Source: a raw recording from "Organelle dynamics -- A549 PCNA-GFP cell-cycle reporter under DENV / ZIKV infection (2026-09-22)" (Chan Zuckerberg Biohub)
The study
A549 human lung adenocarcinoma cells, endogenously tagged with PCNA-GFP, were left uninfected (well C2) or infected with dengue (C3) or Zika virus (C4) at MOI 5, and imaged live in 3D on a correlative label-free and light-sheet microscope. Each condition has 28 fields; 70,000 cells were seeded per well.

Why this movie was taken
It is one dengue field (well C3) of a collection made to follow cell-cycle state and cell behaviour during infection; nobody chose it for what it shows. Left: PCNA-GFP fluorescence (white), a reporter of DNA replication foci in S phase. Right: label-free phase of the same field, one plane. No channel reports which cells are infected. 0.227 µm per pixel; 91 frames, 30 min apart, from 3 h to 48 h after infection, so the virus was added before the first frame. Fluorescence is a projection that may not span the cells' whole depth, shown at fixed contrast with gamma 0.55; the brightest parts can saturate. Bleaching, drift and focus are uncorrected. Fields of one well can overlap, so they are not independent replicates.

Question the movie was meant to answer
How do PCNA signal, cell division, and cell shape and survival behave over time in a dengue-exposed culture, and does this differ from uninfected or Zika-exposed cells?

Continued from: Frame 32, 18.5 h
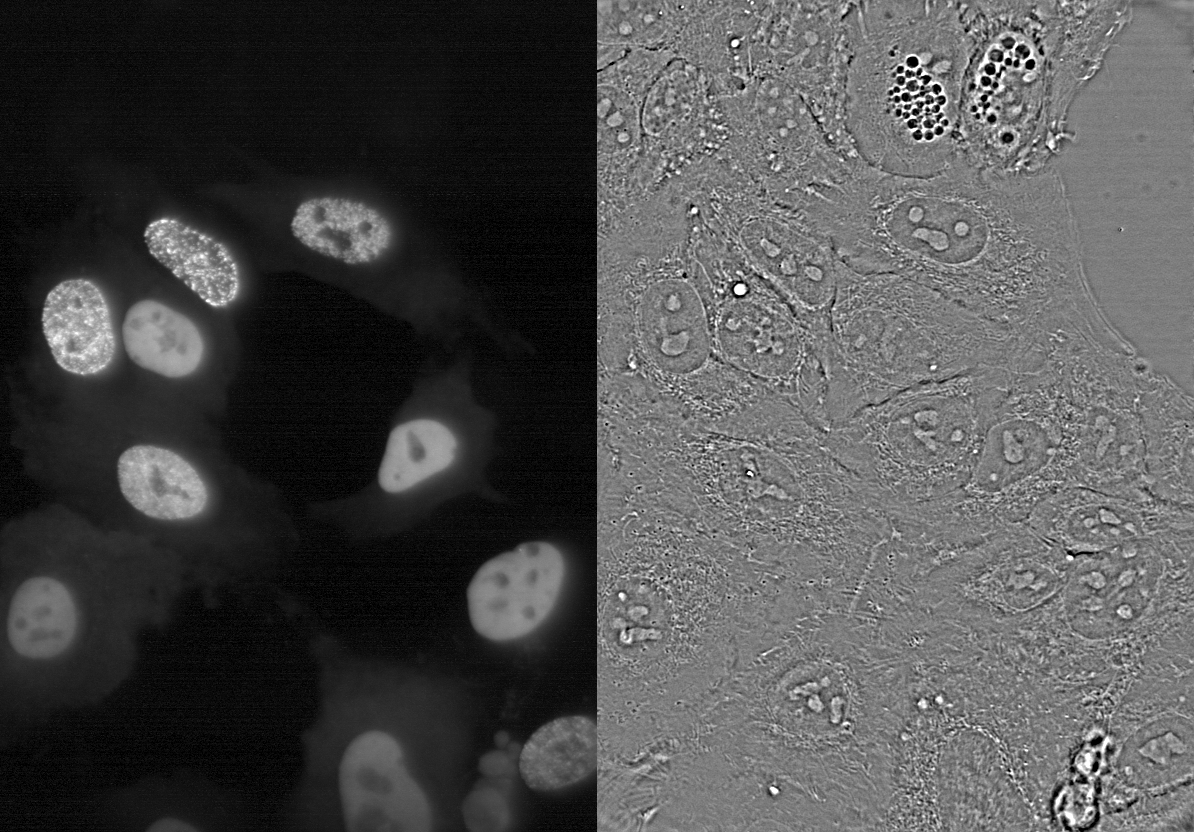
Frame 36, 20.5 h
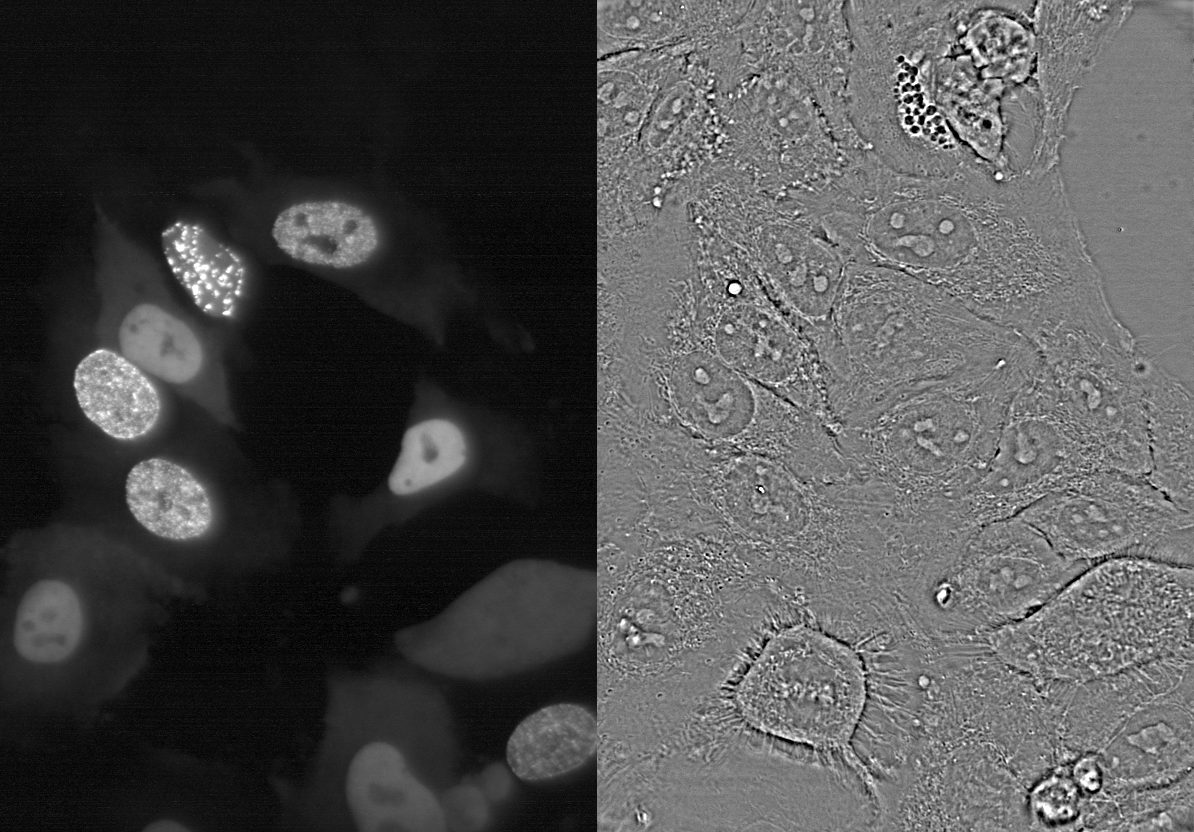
Cells that have finished replicating are now dividing. The large nucleus near the right edge, smooth since 16.0 h, is still intact at 20.0 h. By 20.5 h its PCNA is dim and spread through a contracted, spindle-shaped body, as expected after nuclear-envelope breakdown. That gives a G2 of about 4 h, close to the earlier lower-left cell, and supports the S-phase exit reading. A reporter-negative cell at the lower centre enters mitosis in the same step, rounding on retraction fibres with chromosomes gathering into a plate.

The right-hand vacuolated cell rounds at 20.0 h and is two bodies at 20.5 h. Division is likely, but blebbing death is possible; respreading would decide.

The elongated nucleus concentrates PCNA into fewer, larger foci with cleared nucleoplasm between, so it is probably in late S after about 15 h, a duration that uninfected cells of this experiment also reach. Its round neighbour stays smooth, consistent with G2. The nucleus that began replicating at 12.5 h had nearly lost its visible foci around 18–19 h and sharpens them again by 20.5 h, so its replication continues.

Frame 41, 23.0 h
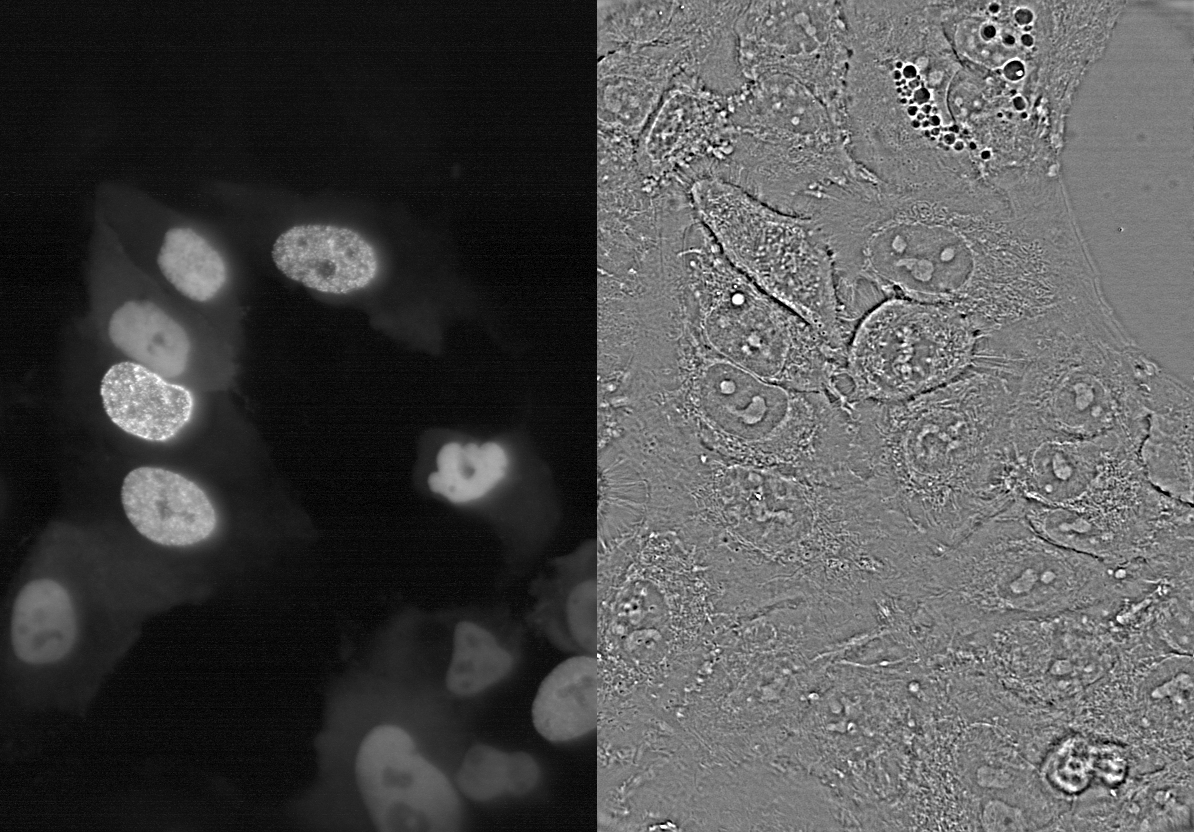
Replication now gives way to division in several cells. The elongated upper nucleus, which began S phase at about 5 h, drops to a few residual PCNA foci at 21.0 h and is smooth by 21.5 h, so its S phase took roughly 16 h, within the 12–17 h seen in uninfected fields. The lower-right nucleus that began at 10.0 h also loses its foci between 20.5 and 22.5 h, an S phase of about 11–12 h. By 23.0 h the elongated nucleus has shrunk and lost its nucleolar shadows while the cell contracts. That fits prophase after a G2 of only about 2 h, though early death could also contract a cell.

The mitotic cell near the right edge rounds at 21.0 h, with PCNA excluded from a chromosome plate. It splits by 21.5 h, and its daughters reimport PCNA. The vacuolated pair respreads into two nucleated cells, confirming division over death. Another reporter-negative cell forms a metaphase plate beside the contracted cell at 23.0 h.

The bright, smooth nucleus right of centre becomes progressively lobed from 21.5 h as its cell retracts its tail, perhaps from cytoskeletal or lamina stress. The round upper-left neighbour stays smooth, at about 6 h in G2.

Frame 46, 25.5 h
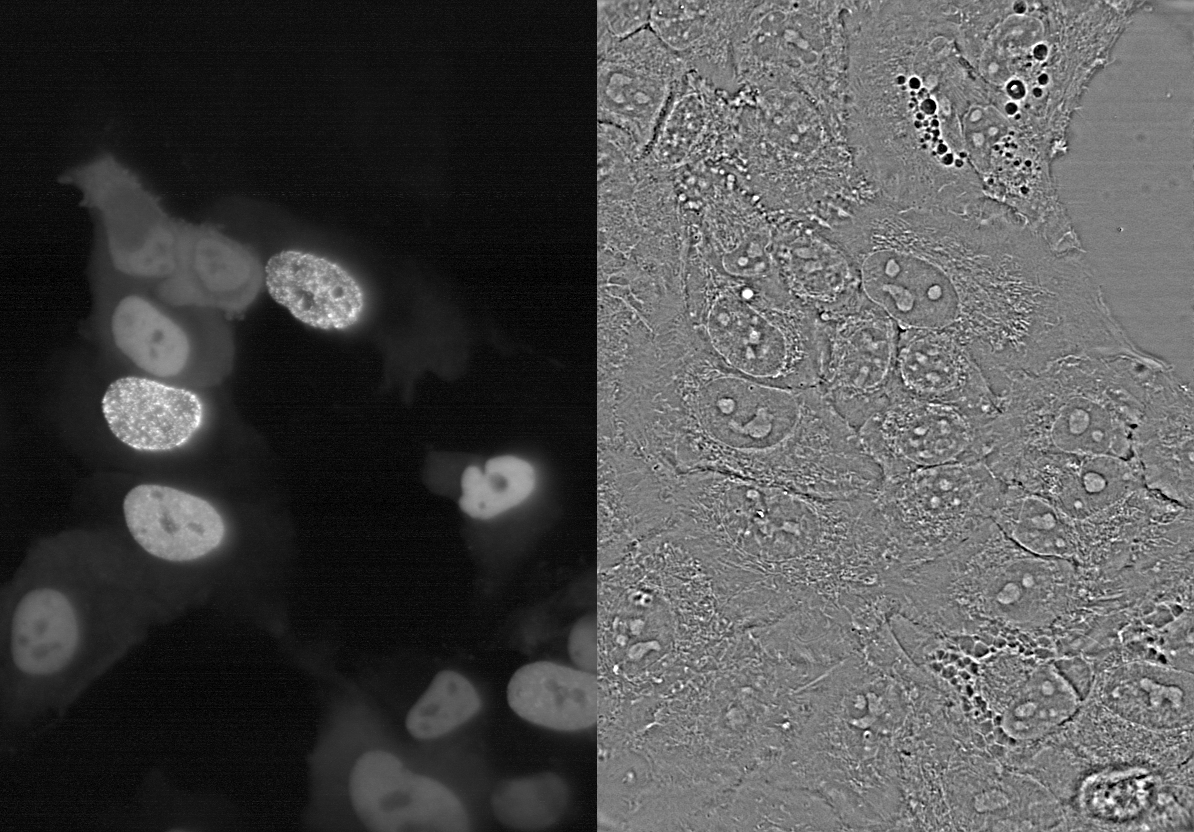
Three cells divide in quick succession. The contracted upper cell was in prophase, not dying: at 23.5 h its PCNA floods the rounded body after nuclear-envelope breakdown, by 24.0 h it has split, and by 25.5 h its respreading daughters show faint nuclear PCNA, as expected from reimport in early G1. So it took about 16 h over S phase and divided after a G2 of only 2 h. The reporter-negative metaphase cell has split by 23.5 h, and another below it rounds, then divides by 24.0 h; all four daughters flatten and re-form nuclei.

The smooth round nucleus remains undivided after about 8.5 h, suggesting G2 delay, of unknown cause. The bright nucleus below loses visible foci at 23.5–24.0 h but regains them by 24.5 h, so this is probably defocus, not S-phase exit. The next nucleus down, replicating since 12.5 h, fades to a faint grain and does not recover by 25.5 h, yet shows no coarse late-S pattern; its replication may be slowing. The topmost replicating nucleus sharpens its foci.

The left-hand daughter of the right-edge division accumulates a ring of pale, closely packed vacuoles from 24.0 h, only 2.5 h after birth, perhaps by endosomal or ER swelling. They differ from the compact, dark vacuoles of the cells at the top, which also occur in uninfected fields.

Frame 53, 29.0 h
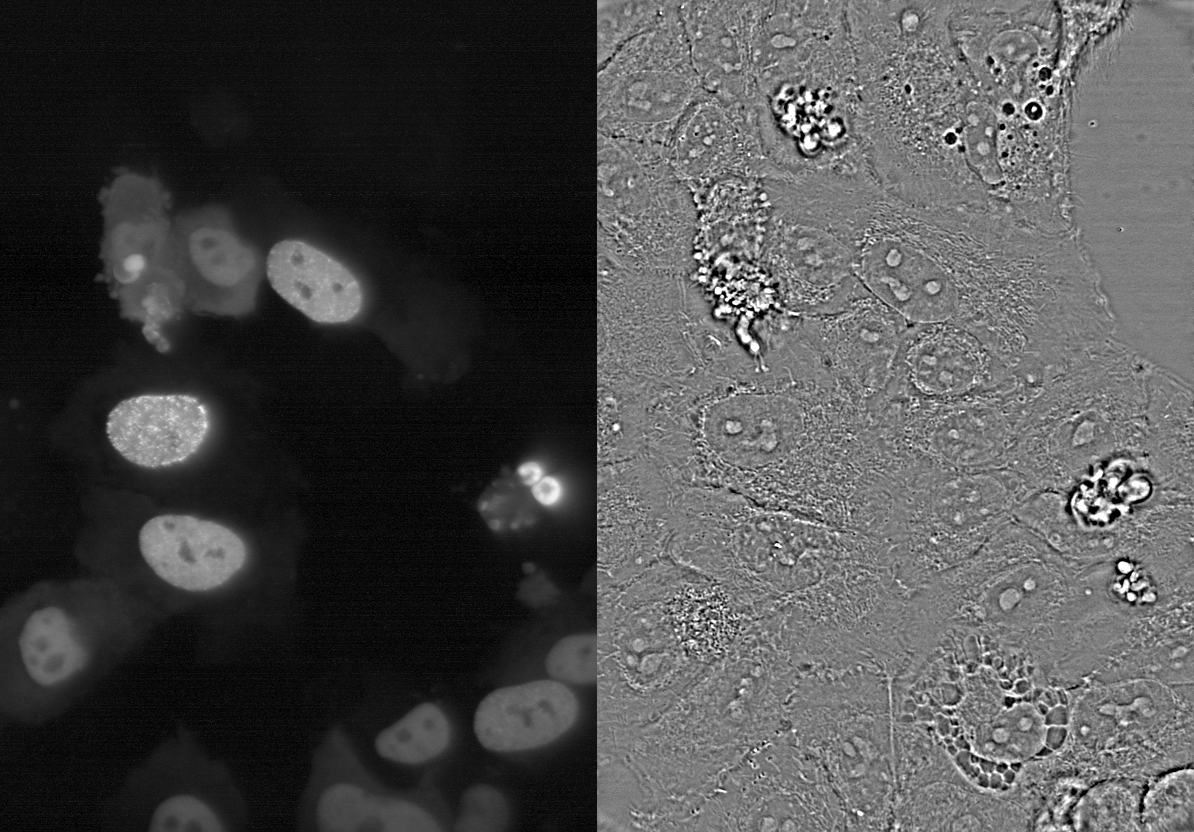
Several cells now die within about an hour of each other. The cell with the lobed nucleus is still flat at 27.0 h, blebs by 28.0 h and sheds a PCNA-containing body by 28.5 h. Its PCNA ends in two compact bodies, probably nuclear fragments of apoptosis, so the earlier lobing may have been stress preceding death. The smooth round nucleus, about 11 h in presumed G2, never divides: its cell contracts and blebs at 28.5 h, then collapses. The left post-mitotic daughter beside it becomes ragged, and a reporter-negative cell above breaks into blebs. This clustering would fit a delayed dengue effect, but neighbour signals or general stress remain possible.

In the PCNA-positive vacuolated cell, vacuoles swell around a still-intact nucleus, probably from endosomal or ER expansion. The topmost replicating nucleus loses most foci by 29.0 h, suggesting S phase is ending after about 13 h; the nucleus at left stays punctate, arguing against field-wide defocus.

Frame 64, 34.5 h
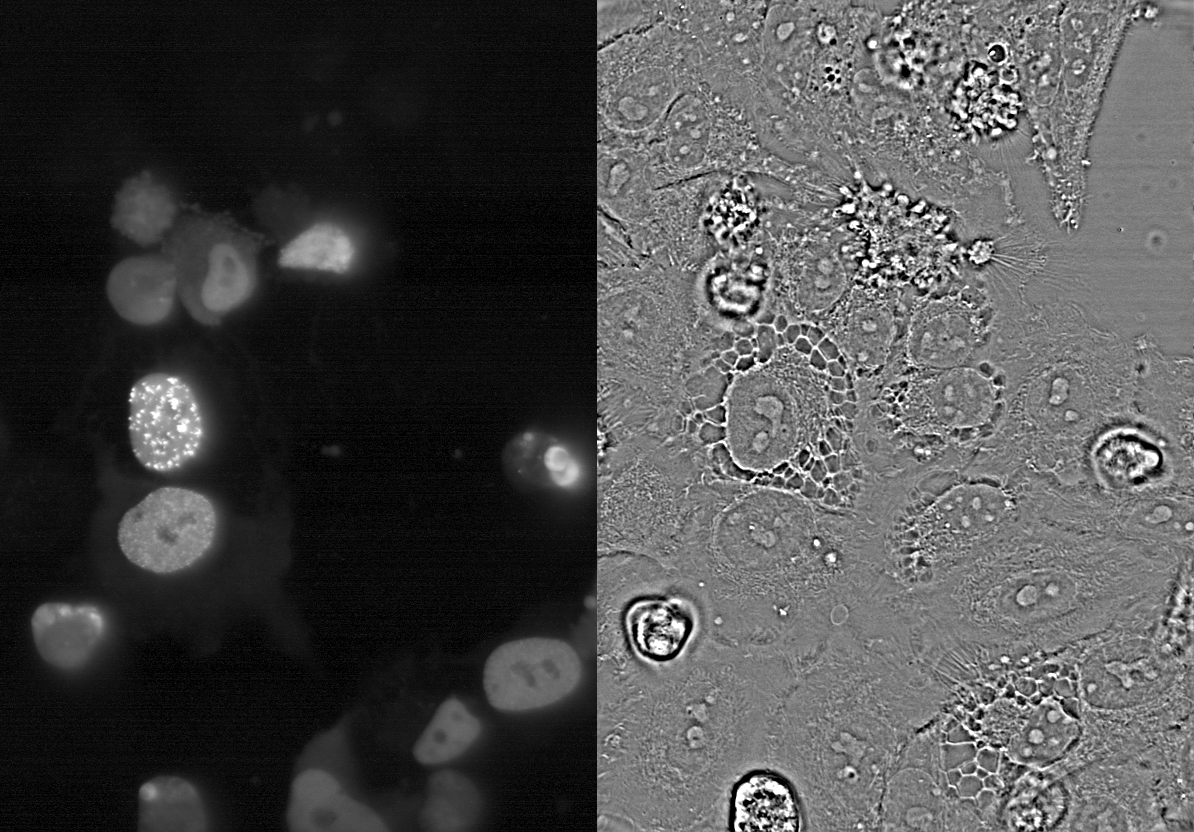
Death is now spreading through the culture while surviving cells keep replicating. It falls on recently divided PCNA-positive cells: the bottom-edge and lower-left cells, presumably the daughters of the 11 h division, bleb by 30.0 h and 31.5 h, and the right-edge daughter of the 21.5 h division blebs by 31.0 h. The left daughter of the 24 h division also collapses by 33.5 h, but its sister keeps a nucleus. None of these daughters showed replication foci while in view, so they probably died in G1. The topmost nucleus stays smooth through 33.5 h, then shrinks to a wedge by 34.5 h as its cell blebs and leaves retraction fibres, probably apoptosis in G2 about 5 h after S phase. The timing fits a dengue effect, but infection is unmarked.

The replicating cell at left builds a ring of vacuoles, plain from about 31.5 h and probably swollen ER or endosomes, while its PCNA foci coarsen into bright clumps, as in later S phase. In the nucleus below, in S phase since 12.5 h, foci that were barely visible at 27–29 h sharpen again from 30–31 h. With no mitosis in between, this is more likely a resumed, prolonged S phase than a new one. Vacuoles also appear in reporter-negative neighbours. The first vacuolated cell keeps its nucleus intact after 10 h, and several dying cells lacked such rings, so vacuolation and death look separable.

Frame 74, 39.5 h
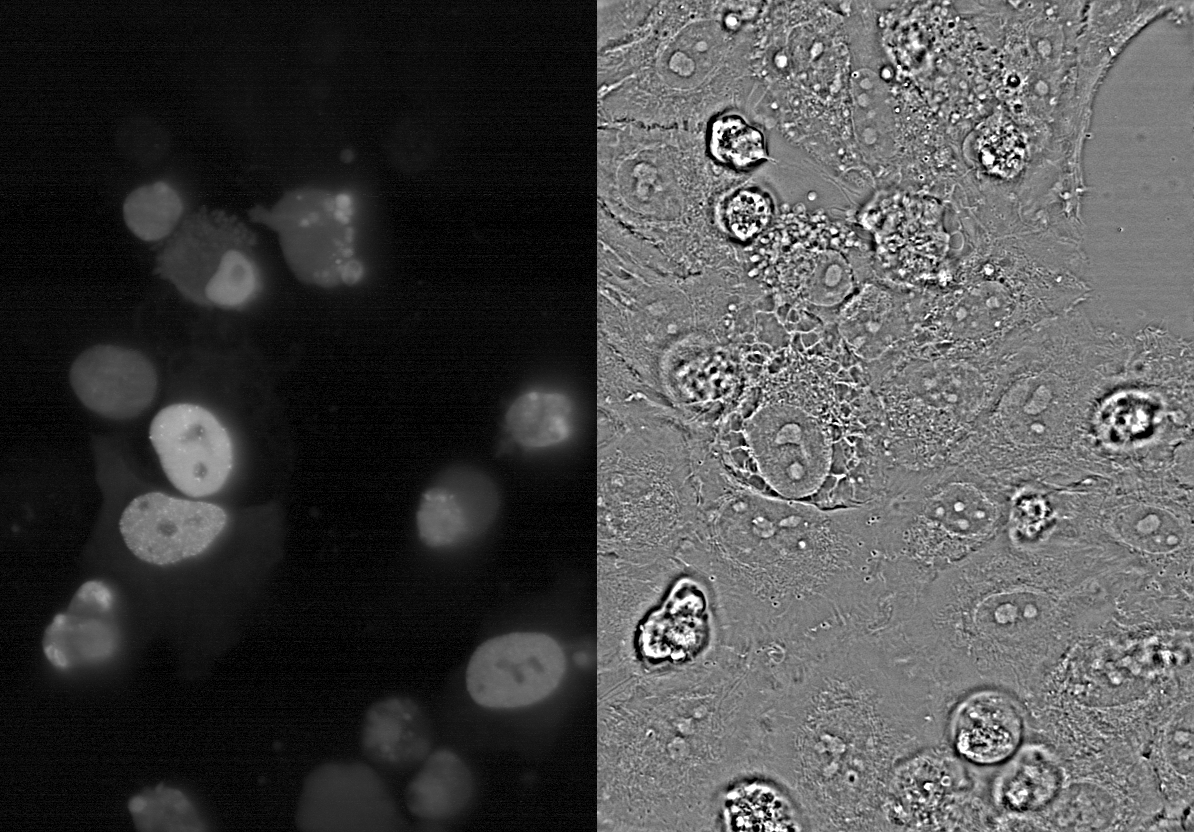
The culture splits further between cells that recover or keep cycling and cells that die. The vacuolated cell at left finishes S phase: its PCNA clumps thin out at 35.0 h and are almost gone by 36.0 h, as expected of clamp unloading and G2. It is the upper-left nucleus that began replicating at 11.0 h, so its S phase took about 25 h, well beyond the 12–17 h of uninfected cells followed in this experiment, which suggests replication stress. It has not divided by 39.5 h, though a few tiny foci are visible, perhaps repair. The nucleus below keeps fine foci 27 h after its S phase began, without reaching a coarse late pattern, so its replication is probably stalled or very slow.

The wedge-shaped nucleus breaks into several PCNA-rich bodies by 35.5 h, supporting apoptosis. The first vacuolated cell, near the lower right, rounds at 35.0 h and loses its intact nucleus by 36.0 h, 14 h after its birth and without replicating, so vacuolation can precede death; its sister is already dead. Yet two central reporter-negative cells lose their vacuoles and stay flat, so it is not always fatal. The large, once central cell at the bottom edge, smooth since 3 h, retracts onto fibres at 37.5 h and blebs by 38.0 h, as does a reporter-negative upper-left cell. The PCNA-positive body newly present right of centre at 39.0 h is probably a detached dead cell that drifted in.

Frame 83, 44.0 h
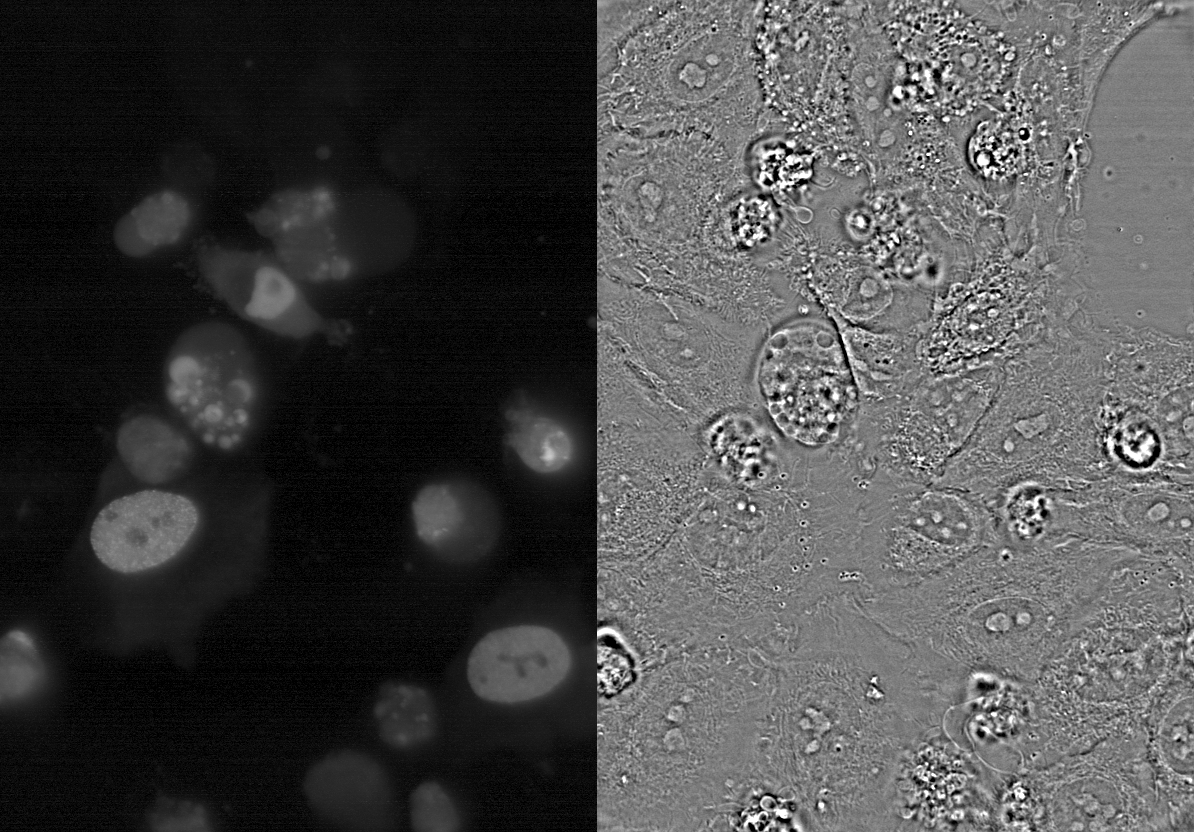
The left-hand vacuolated cell dies about 4–5 h after finishing its 25 h S phase, without dividing. Its nucleus is intact at 40.0 h with a few tiny PCNA foci. By 40.5 h the nucleus has shrunk as the whole cell contracts and blebs, by 41.0 h it is a small intense mass, and by 41.5 h PCNA lies in several bodies, as expected of apoptosis. By 44.0 h a smooth, swollen envelope surrounds the fragments and holds diffuse PCNA, probably secondary necrosis with lost volume control. Replication stress, dengue or both could have contributed. Older dead cells at upper centre and lower right also form swollen blisters.

The neighbour below keeps fine PCNA foci more than 31 h after its S phase began at 12.5 h, about twice as long as uninfected cells need, so its replication looks stalled or extremely slow; its nucleus rounds out once the dying cell withdraws, suggesting released compression. The lower-right nucleus, which left S phase at about 22 h, is still smooth and undivided, a long presumed G2 in a living cell. The surviving sister of the 24 h division loses most of its vesicles and elongates around an intact nucleus, so it may be recovering. A reporter-negative central cell newly becomes wrinkled and vesicle-rich by 44.0 h, probably stressed. No mitosis is evident.

